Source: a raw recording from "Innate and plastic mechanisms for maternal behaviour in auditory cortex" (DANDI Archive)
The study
Mouse pups away from the nest emit ultrasonic distress calls, and virgin females can learn to retrieve them while co-housed with a mother and litter. The authors imaged calcium in excitatory or inhibitory neurons of the auditory cortex of female mice while playing pure tones, recorded pup calls, or calls morphed to be faster or slower. They ask how much of the cortex's sensitivity to calls is innate and how experience and oxytocin shape it.

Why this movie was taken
It is one of many recordings made to compare responses across sounds, cell types and stages of experience. It shows inhibitory neurons in vivo in a pup-naive virgin female (C57BL/6) before co-housing, during calls with changed inter-syllable intervals. The session name suggests morphs of call '61f', listed as a prototype. Sound times are not stored. One grey two-photon panel; brighter means higher calcium; the indicator is not named. The clip runs 0 to 58.62 s, about 0.26 s per frame, from raw frames 700-933 of 2020. A 5-frame (1.3 s) running mean and spatial smoothing blur fast events; photon noise remains. Contrast is fixed; motion and bleaching are uncorrected. Scale unknown; the picture may be rotated or mirrored. It was not chosen for its content and may be uneventful.

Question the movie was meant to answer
Do inhibitory neurons in a naive female change brightness while tempo-morphed pup calls are played, and if so which cells, when and for how long?

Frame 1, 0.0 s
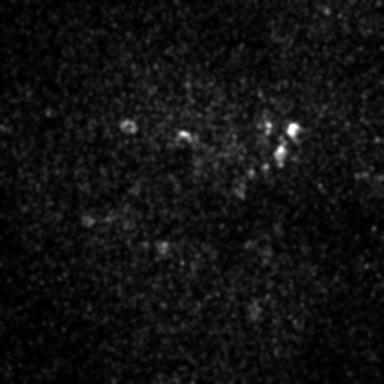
Inhibitory interneurons, a minority of auditory cortical cells, release GABA onto pyramidal neurons and onto each other, setting when and how strongly the cortex answers sound. In these cells, spikes open voltage-gated calcium channels, and the calcium indicator brightens as calcium enters the soma and neurites, then dims over hundreds of milliseconds to seconds as pumps clear it. This naive female has never been co-housed with pups, so the recording probes how her inhibitory network handles pup calls, here with altered gaps between syllables, before maternal experience. In other work, pup exposure and oxytocin reshape the balance of excitation and inhibition for such calls.

At this moment only a few cells stand out from a dim, noisy neuropil, as expected if labelling is restricted to sparse interneurons. Two neighbouring bodies are brightest, with a smaller two-part structure beside them; a beaded row leading away from the lower one is probably a neurite cut by the focal plane. Farther off, one soma forms a ring around a dark centre, consistent with an indicator kept out of the nucleus, and another shows only a bright cap. One frame cannot separate recent firing from high indicator expression or good focus, so whether the bright pair is active, or any sound is playing, remains open.

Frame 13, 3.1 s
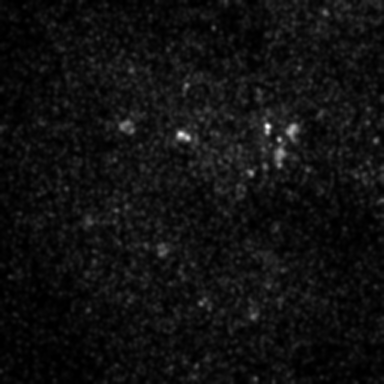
The bright pair was probably caught near the peak of a calcium transient, which would mean that part of its starting brightness came from recent firing. Both somata brighten by a further sixth or so over the first 0.7 s, and the ring-shaped soma brightens with them. The lower one then fades clearly by 1.5 s, while the upper holds until about 2 s and drops to a dim, irregular body, at less than half its peak, by 3.1 s. Decay over one to two seconds fits calcium extrusion and indicator unbinding once spiking slows, and the stagger suggests that the two interneurons stopped firing at different times or clear calcium at different rates.

The fall is not shared by all structures: the small two-part structure and the capped soma end as bright or slightly brighter. However, the cap changes from an arc into two lobes, the ring loses its crisp outline and a new punctum appears between the two somata, so a slight focal shift probably contributes to these gains and perhaps to the pair's dimming. Without sound times, none of this can be assigned to a call.

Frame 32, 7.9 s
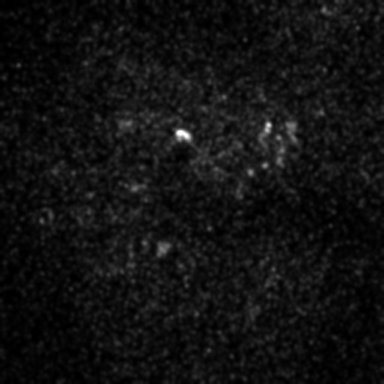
The pair of interneurons brightens again and fades, which could be a second shared calcium transient, but tissue movement through the focal plane probably accounts for much of it. Both somata are dim at 4.6 s, bright and rounded at 5.6 s, and fading by 6.4 s, the lower one sooner, as before. Shared input would recruit neighbours together like this. However, the beaded row weakens as the somata peak, and by 7.9 s the upper soma has become a wedge with a trailing process, while a curved neurite appears below the two-part structure. Calcium alone would not redraw these outlines, so my earlier reading of the first fade as calcium clearance was too confident.

The capped cell is also bright at 5.6 s, with a neurite leaving it, dips by 7.2 s, then is brightest at 7.9 s, when the pair is dim. Either it fired separately or the new plane cuts it more favourably. No response can be tied to a call.

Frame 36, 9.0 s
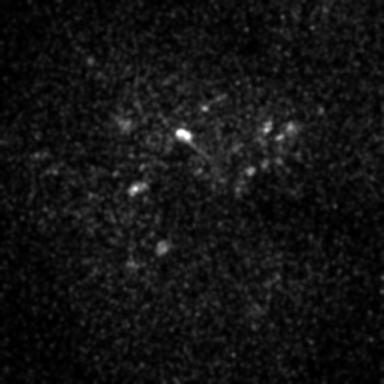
The imaging plane is sliding through this tissue, so it is hard to say which interneurons are firing. The whole field steps sideways by about a tenth of a soma's width in this second and the diffuse neuropil signal rises, which a change in one cell's calcium would not produce. As the section changes, a curved neurite below the two-part structure fades, the upper cell of the pair loses its trailing process and becomes a rounded, still dim body, and a thin neurite ending in a bright swelling appears near the capped cell. A faint ring-shaped soma is lost as well, and the lower cell of the pair sinks almost to background.

A small body on the far side of the capped cell from the pair climbs steadily from barely visible to a bright two-lobed shape within about a second. Calcium entry could do this, and the running mean would turn an abrupt rise into such a ramp. Because its rise keeps pace with the shift of the field, however, it is more probably a cell that normally lies just out of the plane and is being carried into it. The capped cell also brightens while more of its neurite comes into view, which fits the same movement without excluding firing.

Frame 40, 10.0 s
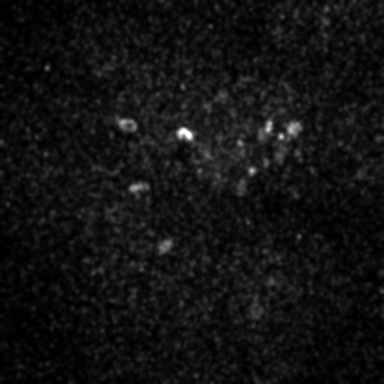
The tissue is still displaced in the focal plane, and different parts of the cells are now in section: the capped cell is again an arc and a ring-shaped soma is crisp beside it, as in the opening view, although the field lies as far to one side as it did a second ago and has not returned. The ring sharpens from a vague patch within about half a second as its dark centre, probably an indicator-free nucleus, comes into section. Meanwhile the capped cell's neurite fades progressively while its soma stays bright, and the nearby neurite with a swelling almost disappears. A plane leaving the processes and entering the somata explains all this better than calcium.

The small body that had come into view dims steadily and flattens from two lobes into a thin bar, as expected if the plane is moving off it, though calcium clearance could add to the fall. Across from it, the upper cell of the pair broadens into a lobed soma, so its gain is also ambiguous. None of this demonstrates a sound response.

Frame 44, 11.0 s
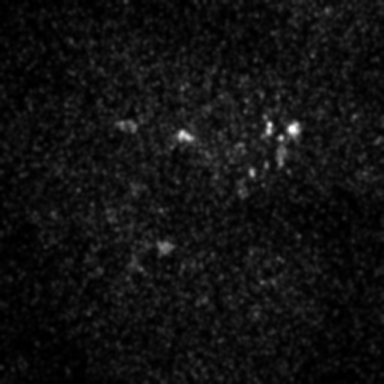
The upper cell of the original pair brightens steadily over about a second, but the tissue is moving back into place at the same time, so a calcium rise and refocusing cannot yet be separated. Spiking that opens calcium channels in this one interneuron would fit the gain of about half. However, the field slides most of the way back to its usual position in this second, the upper bead of the two-part structure next to the soma also brightens by about a third, and the soma's outline tightens around a bright core. Below the punctum, a faint patch resolves into an elongated body, probably the lower cell returning to the plane.

Elsewhere cells lose signal. The thin bar fades almost to background, the ring dims and its dark centre becomes less distinct, and the capped cell weakens more modestly. Calcium clearance could dim them at this pace, but their loss coincides with the same return movement. No sound response can be assigned.

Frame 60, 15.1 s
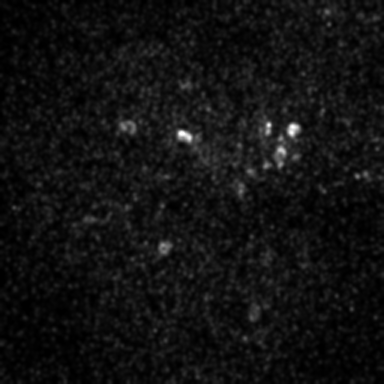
The original pair of interneurons probably fires together early in this interval, giving the clearest candidate calcium transient so far. The elongated body, probably the lower cell, brightens strongly by 11.8 s, stays bright at 12.3 s and falls by 13.1 s, while the upper cell peaks alongside it but remains bright to the end. The nearby two-part structure barely changes, so a general focus gain is unlikely, and shared excitatory input or release from inhibition could recruit both neighbours. Their unequal decay would fit longer spiking or slower calcium clearance in the upper cell. This makes shared activity in the earlier joint brightening more plausible than I allowed.

Later changes look more like movement. The capped cell briefly shows a thin curved neurite near 13.1 s, and by 15.1 s the lower cell and a distant soma show dim centres, probably nuclei entering the plane. The capped soma's gradual gain is therefore ambiguous, and no call can be linked to the transient.

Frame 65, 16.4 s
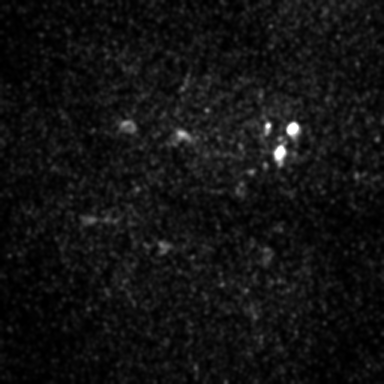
The original pair of interneurons very probably fires together again, in the strongest joint calcium rise so far. The lower cell begins to brighten by 15.6 s, and by 15.9 s both somata are intensely bright, remaining so at 16.4 s while the two-part structure beside them changes little. Spiking driven by shared excitation, or by release from inhibition, would recruit neighbours like this. Averaging blurs the onset, and display saturation hides any further climb. The lower cell's dim centre fills in, either because strong cytoplasmic signal swamps the nucleus or because the plane leaves it.

The capped cell fades steadily over the same second, so activation is not general. However, a thin neurite appears near it and the distant soma loses its ring, so movement continues and its fade need not be calcium clearance. The pair has now brightened jointly at about 5.6, 12 and 16 s, which favours recurring co-activation, but without sound times calls and spontaneous activity remain equally possible.

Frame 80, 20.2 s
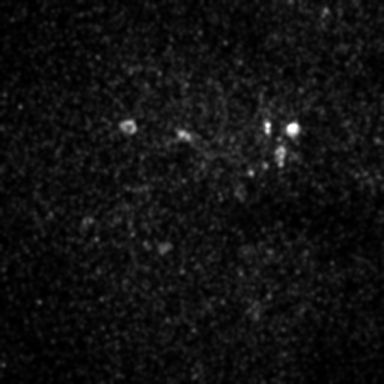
The lower interneuron of the pair is clearing its calcium load while its neighbour stays loaded, so their joint rise ends at different times, as it did before. The lower soma weakens by 17.7 s, stays moderately bright to 19.5 s, and is dim by 20.2 s. This decay is slower than the one near 13 s, which would fit spiking that tapers off rather than stops. The upper soma remains near saturation, so it probably keeps firing or clears calcium more slowly; clipping hides any partial decline.

As the lower cell dims, its dark centre returns in place, so its filling in at 16.4 s was probably strong cytoplasmic signal swamping an indicator-poor nucleus rather than a plane change.

Farther away, beyond the arched cell body, a ring-shaped soma brightens from about 18.4 to 19.5 s, then eases. It may have fired separately, but its rim also sharpens and the puncta below the pair become crisper, so refocusing could contribute. Neither change can be tied to a call.

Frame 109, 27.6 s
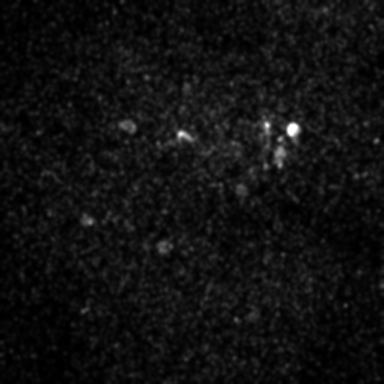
The lower interneuron of the pair probably fires again on its own schedule, as the upper cell's high calcium briefly sags. The lower soma is still fairly dim at 22.8 s, brightens by 24.1 s, stays bright through 25.1 and 26.4 s, then falls by 27.6 s. Its partner stays bright, as it has since about 16 s, but not steadily: it sags around 21 s and again from 24.1 to 24.6 s, when it loses at least a fifth of its signal and almost drops out of saturation just as the lower cell climbs, before recovering by 26 s. This looks more like repeated bouts of spiking than a single load cleared slowly, and it gives no support for shared drive at this onset.

The ring-shaped soma beyond the arched cell brightens again at 21.5 s and drops by 24.1 s, before the lower cell peaks. It dims with its ring largely preserved, so calcium clearance is more likely than the refocusing I allowed earlier, and these neurons are not all active together.

Some movement persists: by 27.6 s the lower bead of the two-part structure has weakened to a trailing strand, and the lower soma dims without its dark centre returning. No call can be assigned.

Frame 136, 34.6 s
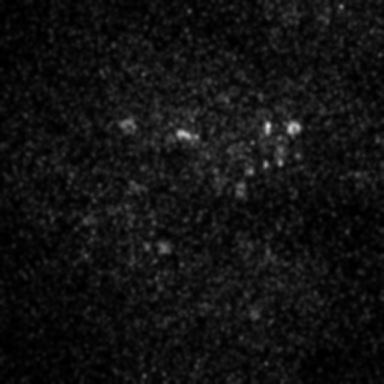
The upper interneuron of the pair finally unloads its calcium, ending about 15 s of high but uneven signal. It has already dropped out of saturation at 28.7 s, partly recovers by 31 s, then falls from 31.2 to 32.3 s to little more than half its level, regains some at 33.3 s and is a ring by 34.6 s. Such sharp falls and recoveries argue against my suggestion of unusually slow clearance; repeated spiking that then lapsed is likelier. Its dark centre is probably a nucleus previously swamped by cytoplasmic signal, as in the lower cell.

The lower soma also reaches a low at 28.7 s, brightens at 29.7 s, and then declines unevenly to faint by 34.6 s without sharing the upper cell's rebound at 33.3 s. The joint low and recovery around 29 s could reflect common input, but movement may contribute, because the lower cell's base and the upper cell's process come into view there, and later the two-part structure fuses into a rod. The arched cell stays bright throughout, so there is no general loss of activity or focus. No call can be assigned.

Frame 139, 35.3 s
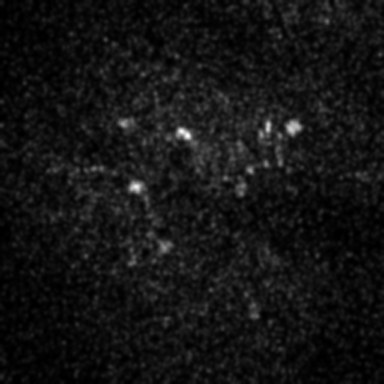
The imaging plane shifts again, carrying into section an interneuron that normally lies just outside it, probably the same small body that surfaced beyond the capped, arched cell around 9 s. Its soma climbs from a faint patch at 34.6 s to bright by 35.1 s, then nearly levels off, while a thin process leaving it and a beaded neurite nearby emerge. The whole field steps sideways by about a tenth of a soma's width, in the same direction as at 9 s, and the diffuse neuropil signal rises with it. A recurring excursion to the same depth explains this better than firing, although spike-driven calcium could add to the soma's signal.

The arched cell brightens and resolves into two lobes, the ring-shaped soma beyond it shrinks to a one-sided patch, a curved strand appears beside the rod, and the lower cell of the pair almost disappears, as it did at 9 s. The upper cell of the pair loses its dark centre with little gain at its rim, so here the plane is probably leaving the nucleus, rather than calcium signal swamping it. No call can be assigned.

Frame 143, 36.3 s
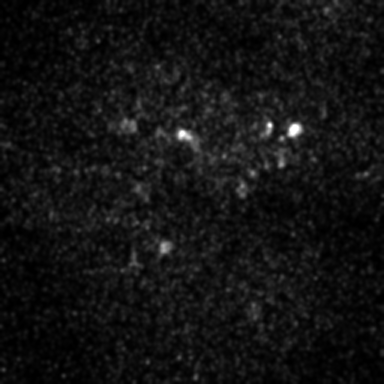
The hidden interneuron beyond the arched cell was probably only glimpsed during a brief movement of the tissue rather than caught firing. Its soma holds bright to 35.8 s, weakens at 36.1 s and is almost gone by 36.3 s, and its process and the nearby beaded neurite fade too. An appearance lasting little longer than the 1.3 s averaging window, with no lingering tail, fits a short excursion better than calcium clearance, and weakens the spiking alternative I left open.

The upper interneuron of the pair probably loads with calcium again: its soma brightens from 35.8 s and is compact and near saturation by 36.3 s, well above the dim ring at 34.6 s. The lower cell stays faint, so they are not co-activated this time. However, the rod curls into a bright bead with a tail and the arched cell regains its arc, so refocusing may inflate the upper cell's rise. No call can be assigned.

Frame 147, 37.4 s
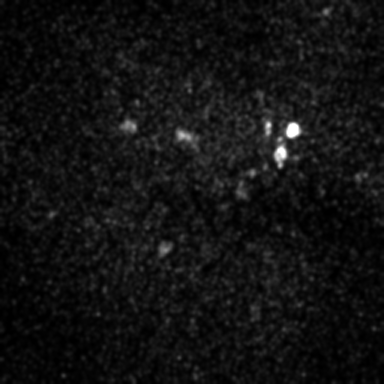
The lower interneuron of the pair probably joins its already loaded neighbour in firing, about a second late. Its soma is still a faint streak at 36.6 s, brightens by 36.9 s, and is an intense oval by 37.1 to 37.4 s, while the upper soma stays saturated and becomes rounder. I said the two were not co-activated this time, but that was premature: their calcium signals now overlap, with staggered onsets. Shared drive reaching the cells with different strengths could produce this lag, as could independent firing.

A focus change may inflate the lower cell's rise. The nearby bead with a tail becomes two beads again, as in the opening view, a thin branched neurite far from the pair disappears, and the lower soma shows an off-centre dim patch, probably its nucleus. However, the beads do not brighten with it, so calcium entry is the better explanation for most of the gain.

The arched cell fades steadily, through calcium clearance or movement out of the plane, so activation is not general. No call can be assigned.

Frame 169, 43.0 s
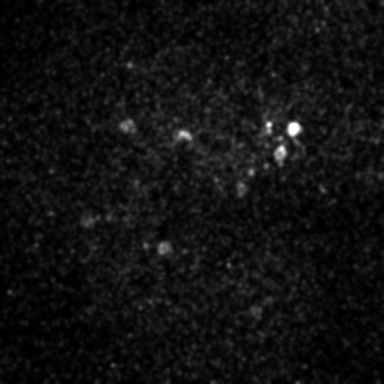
The lower interneuron of the pair goes through another cycle of calcium loading and unloading while the upper one stays loaded and only begins to ease. The lower soma is bright to 39.2 s, dims by 40.2 s, brightens again at 41.2 to 42.0 s and is clearly weaker by 43.0 s. The last fall exposes its dark centre with the outline largely kept, so calcium clearance after spiking slows is likely. The 40.2 s dip is less certain, because the soma narrows toward its base and the punctum above it brightens, as expected if the plane shifted.

The upper soma is at its brightest of the clip so far around 39 s, which fits sustained or repeated spiking. Clipping hides small modulations, but from about 42 s its saturated core shrinks, to little more than half its area by 43.0 s, so its calcium is probably starting to fall as well. The thin process beside it at 43.0 s probably came into focus.

The arched cell regains brightness and a crisp arc by 41.2 s, and the ring-shaped soma beyond it also sharpens then. Refocusing probably contributes to both, so the arched cell's earlier fade was probably partly movement. No call can be assigned.

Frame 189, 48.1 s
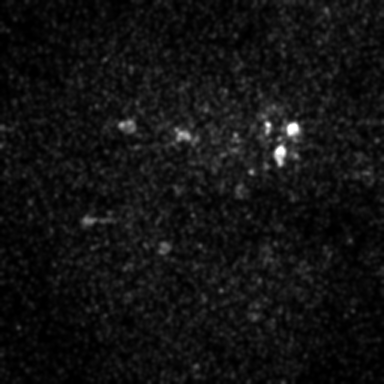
Both interneurons of the pair unload and then reload their calcium, so the upper cell does not stay loaded through this interval. The lower soma reaches its low at about 43.6 s and the upper about half a second later, at 44.2 s, when it has lost over a third of its signal and its saturated core is gone. Its outline and the two-part structure beside it hardly change, so a lapse in spiking explains this better than movement. Both have partly recovered by 45 s, as would follow renewed shared drive, though independent firing is not excluded.

The lower cell then climbs further, is intense by 46.3 s and holds to 48.1 s. A climb this much longer than the averaging window suggests spiking that built up or repeated. Its dark centre is swamped again and its tapering base, probably the start of a process, brightens with it. The upper cell recovers to 46.4 s, dips to a dimmer disc at 47.6 s while the lower stays intense, and is bright again at 48.1 s, so the two are only partly coupled.

Movement persists: the arched cell shows two thin processes at 44.8 s and breaks into lobes by 48.1 s without losing much total signal. At 44.8 s a faint soma below the pair briefly shows a process reaching toward the beaded row, which may therefore belong to it rather than to the lower cell. No call can be assigned.

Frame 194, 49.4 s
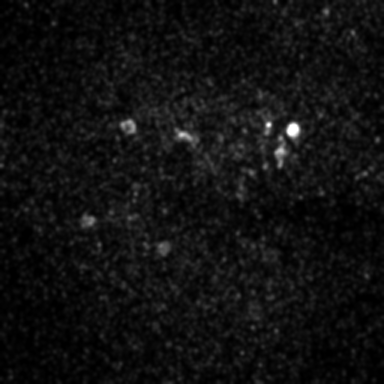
The lower interneuron of the pair is probably unloading calcium after its long build-up, while its upper neighbour, recovered from its dip at 47.6 s, is saturated again. The lower soma is still intense at 48.4 s, weakens from 48.6 s and is at about half its peak by 49.4 s. This steady fall over about a second would fit extrusion once spiking lapses, though averaging stretches an abrupt drop into a ramp. The upper soma rises slightly further over the same second, and the ring-shaped soma beyond the arched cell brightens to a peak near 49 s, so the loss is not general.

Movement probably exaggerates the lower cell's fall. As it dims, its base separates as a strand and a thin link appears toward the punctum above, instead of the clean dark centre exposed at 43.0 s. The punctum may therefore be part of this cell's process, which would explain why it brightened when the soma narrowed at 40.2 s. Elsewhere the arched cell regains its arc, the ring-shaped soma shows a clearer dark centre, and a distant soma loses its trailing neurite and rounds up, so the plane is leaving some processes and entering cell bodies, and the ring's gain could be partly refocusing. No call can be assigned.

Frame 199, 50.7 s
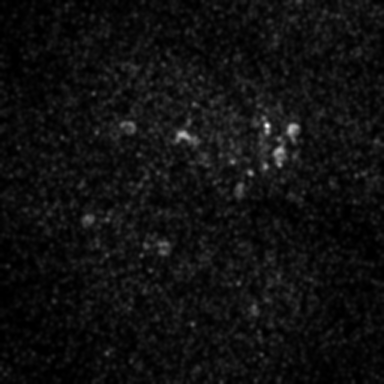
The upper interneuron of the pair now unloads its calcium, trailing its lower neighbour by roughly a second and ending a loaded period of about 14 s that was broken by dips near 44 and 47.6 s. Its soma begins to fall at 49.7 s, then dims steadily to a moderate crescent around an off-centre dark patch, probably its nucleus, by 50.7 s. Firing that lapses would let extrusion dim the cell this way, as near 32 s, though averaging could stretch an abrupt drop into this ramp. The lower cell also tended to fade first in earlier joint rises, so shared drive may be withdrawn while the upper cell fires longer.

The fall is shared by other cells: the ring-shaped soma loses about half its signal and fades to an arc, a distant soma loses about a third, and the diffuse neuropil dims by about a tenth. A drop in activity across this local network would do this. A plane leaving several somata would too, but it would not obviously dim the neuropil, and the arched cell and the two-part structure change little while the beaded row grows crisper. Both causes probably contribute. No call can be assigned.

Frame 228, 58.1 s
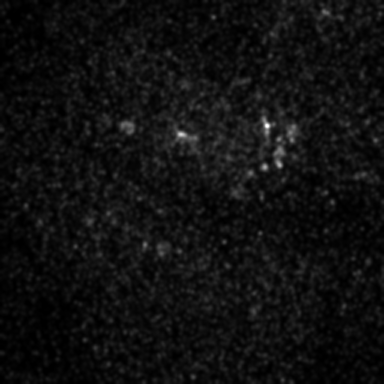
The upper interneuron of the pair stays in a low-calcium state for this interval, while the lower one probably fires once more on its own. The upper soma falls further by 52.0 s, recovers only modestly at 54.3 and around 57 s, and is faint and patchy by 58.1 s. The lower soma brightens from about 54.5 s and peaks at 55.3 s at nearly twice its preceding level, about as bright as in the joint rise near 12 s, then fades by 57 s. Its outline stays compact and the upper cell does not follow, so spiking in this one cell is the likeliest cause and shared drive is not supported here. Otherwise spiking in both has probably become sparse. Bleaching is unlikely to explain the low state, because the bead beside them stays very bright.

Movement continues: the beaded row sharpens around 55.6 s, so refocusing may add to the lower cell's rise. By 58.1 s the bead carries strands in several directions, the lower cell's base sharpens as its soma dims, and the arched cell thins after brightening at 56.8 s. The two-part structure is therefore probably a neurite varicosity or branch point, not a small soma. These naive inhibitory cells clearly change brightness, but without sound times no call response can be assigned.

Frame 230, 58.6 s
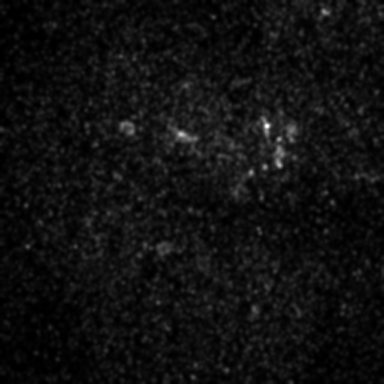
The pair of interneurons ends the clip still in its low-calcium state, with no new transient: the upper soma stays a diffuse patch and the lower one stays dim above its brighter base. Spiking in both is probably still sparse, although half a second, less than the averaging window, is too short to judge this independently.

The small changes look like movement of the tissue through the focal plane. The arched cell loses some of its bright core as its outline lengthens at both ends, and the ring-shaped soma beyond it regains a crisper rim. In the beaded row, the bead nearer the pair weakens while the next one sharpens. A faint strand runs from that farther bead to the dim soma below, which modestly supports the suggestion that the row is a process of that cell.

These naive inhibitory cells therefore show probable calcium transients of one to a few seconds, and in the upper cell loaded periods of over ten seconds broken by partial dips, but without sound times none can be assigned to a call.

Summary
Inhibitory interneurons release GABA to control when and how strongly auditory cortex answers sound. Their spikes admit calcium, which brightens the indicator until extrusion dims it. In this naive female, two neighbouring interneurons changed most. They were bright together in the first second, probably fired together near 12 s and very probably near 16 s; a joint rise at 5.6 s is less certain. The upper cell was then loaded to about 31 s, with dips near 24.5 and 28.7 s, fell to a dim ring by 34.6 s, and was loaded again from 36.3 to about 50 s, with dips near 44.2 and 47.6 s. The lower cell cycled within these periods, brightening around 24–26, 37–39, 41–42 and 46–48 s. Both then fell to a low state, apart from one separate rise of the lower cell at 55.3 s.

Tissue movement repeatedly redrew somata and neurites. Two excursions, near 9 and 35.5 s, shifted the whole field by about a tenth of a soma's width and brought the same small, normally hidden cell and its neighbouring neurites into view; its brightening should not be read as a response. Movement does not readily explain everything: near 44 s the upper cell lost over a third of its signal while its outline and the beads beside it hardly changed.

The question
The movie answers it partly. Some inhibitory cells change brightness, chiefly the pair. Frames at 11.8–12.3 and 15.9–16.4 s show joint rises; 43.0, 44.2 and 46.4 s show the upper cell falling out of saturation and reloading; and 43.0 s shows the lower cell dimming with its outline largely kept. Single rises last one to a few seconds, and the upper cell's loaded periods over ten seconds with dips. A ring-shaped soma probably changes separately at about 18–24 s and again near 49 s, while the arched cell's largest gains fall in the two excursions. Whether any change occurs during or because of a tempo-morphed call is not answered at all, because sound times are missing. In the same mouse's pure-tone recording the upper cell also stays bright for several seconds at a time, so such periods are not specific to calls, and spontaneous activity fits equally well.

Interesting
1. The upper interneuron stays loaded for 13–15 s, with partial dips, while its neighbour cycles more deeply over seconds. They may be different interneuron subtypes, or differ in indicator expression and calcium buffering. I am fairly sure of the contrast, though saturation hides small modulations, and unsure of the cause. The dips recover within a second or so, which argues against slow clearance alone. Unclipped imaging with targeted recording and subtype staining would test it.

2. The lower cell tends to dim first, near 1.5, 13, 17.7, 43.6 and 49 s, by about half a second or more, yet the upper loaded first near 36 s. Shared drive could be withdrawn while the upper cell fires longer. Confidence is moderate to low, given averaging and movement. Motion-corrected recordings over many episodes, with paired electrophysiology, would show whether the order and shared input are real.

3. After both excursions, the upper cell and then the lower one brighten strongly within about three seconds. This may be only their return to the plane, but it could be behavioural: in other work, axial shifts of several microns during running distort apparent calcium signals [PMC7318612], and arousal changes in mouse auditory cortex had only subtle effects on overall activity while modulating somatostatin and other neurons individually [PMC10216262]. This is a guess; tracking running and pupil size with a calcium-insensitive second fluorophore would separate them.

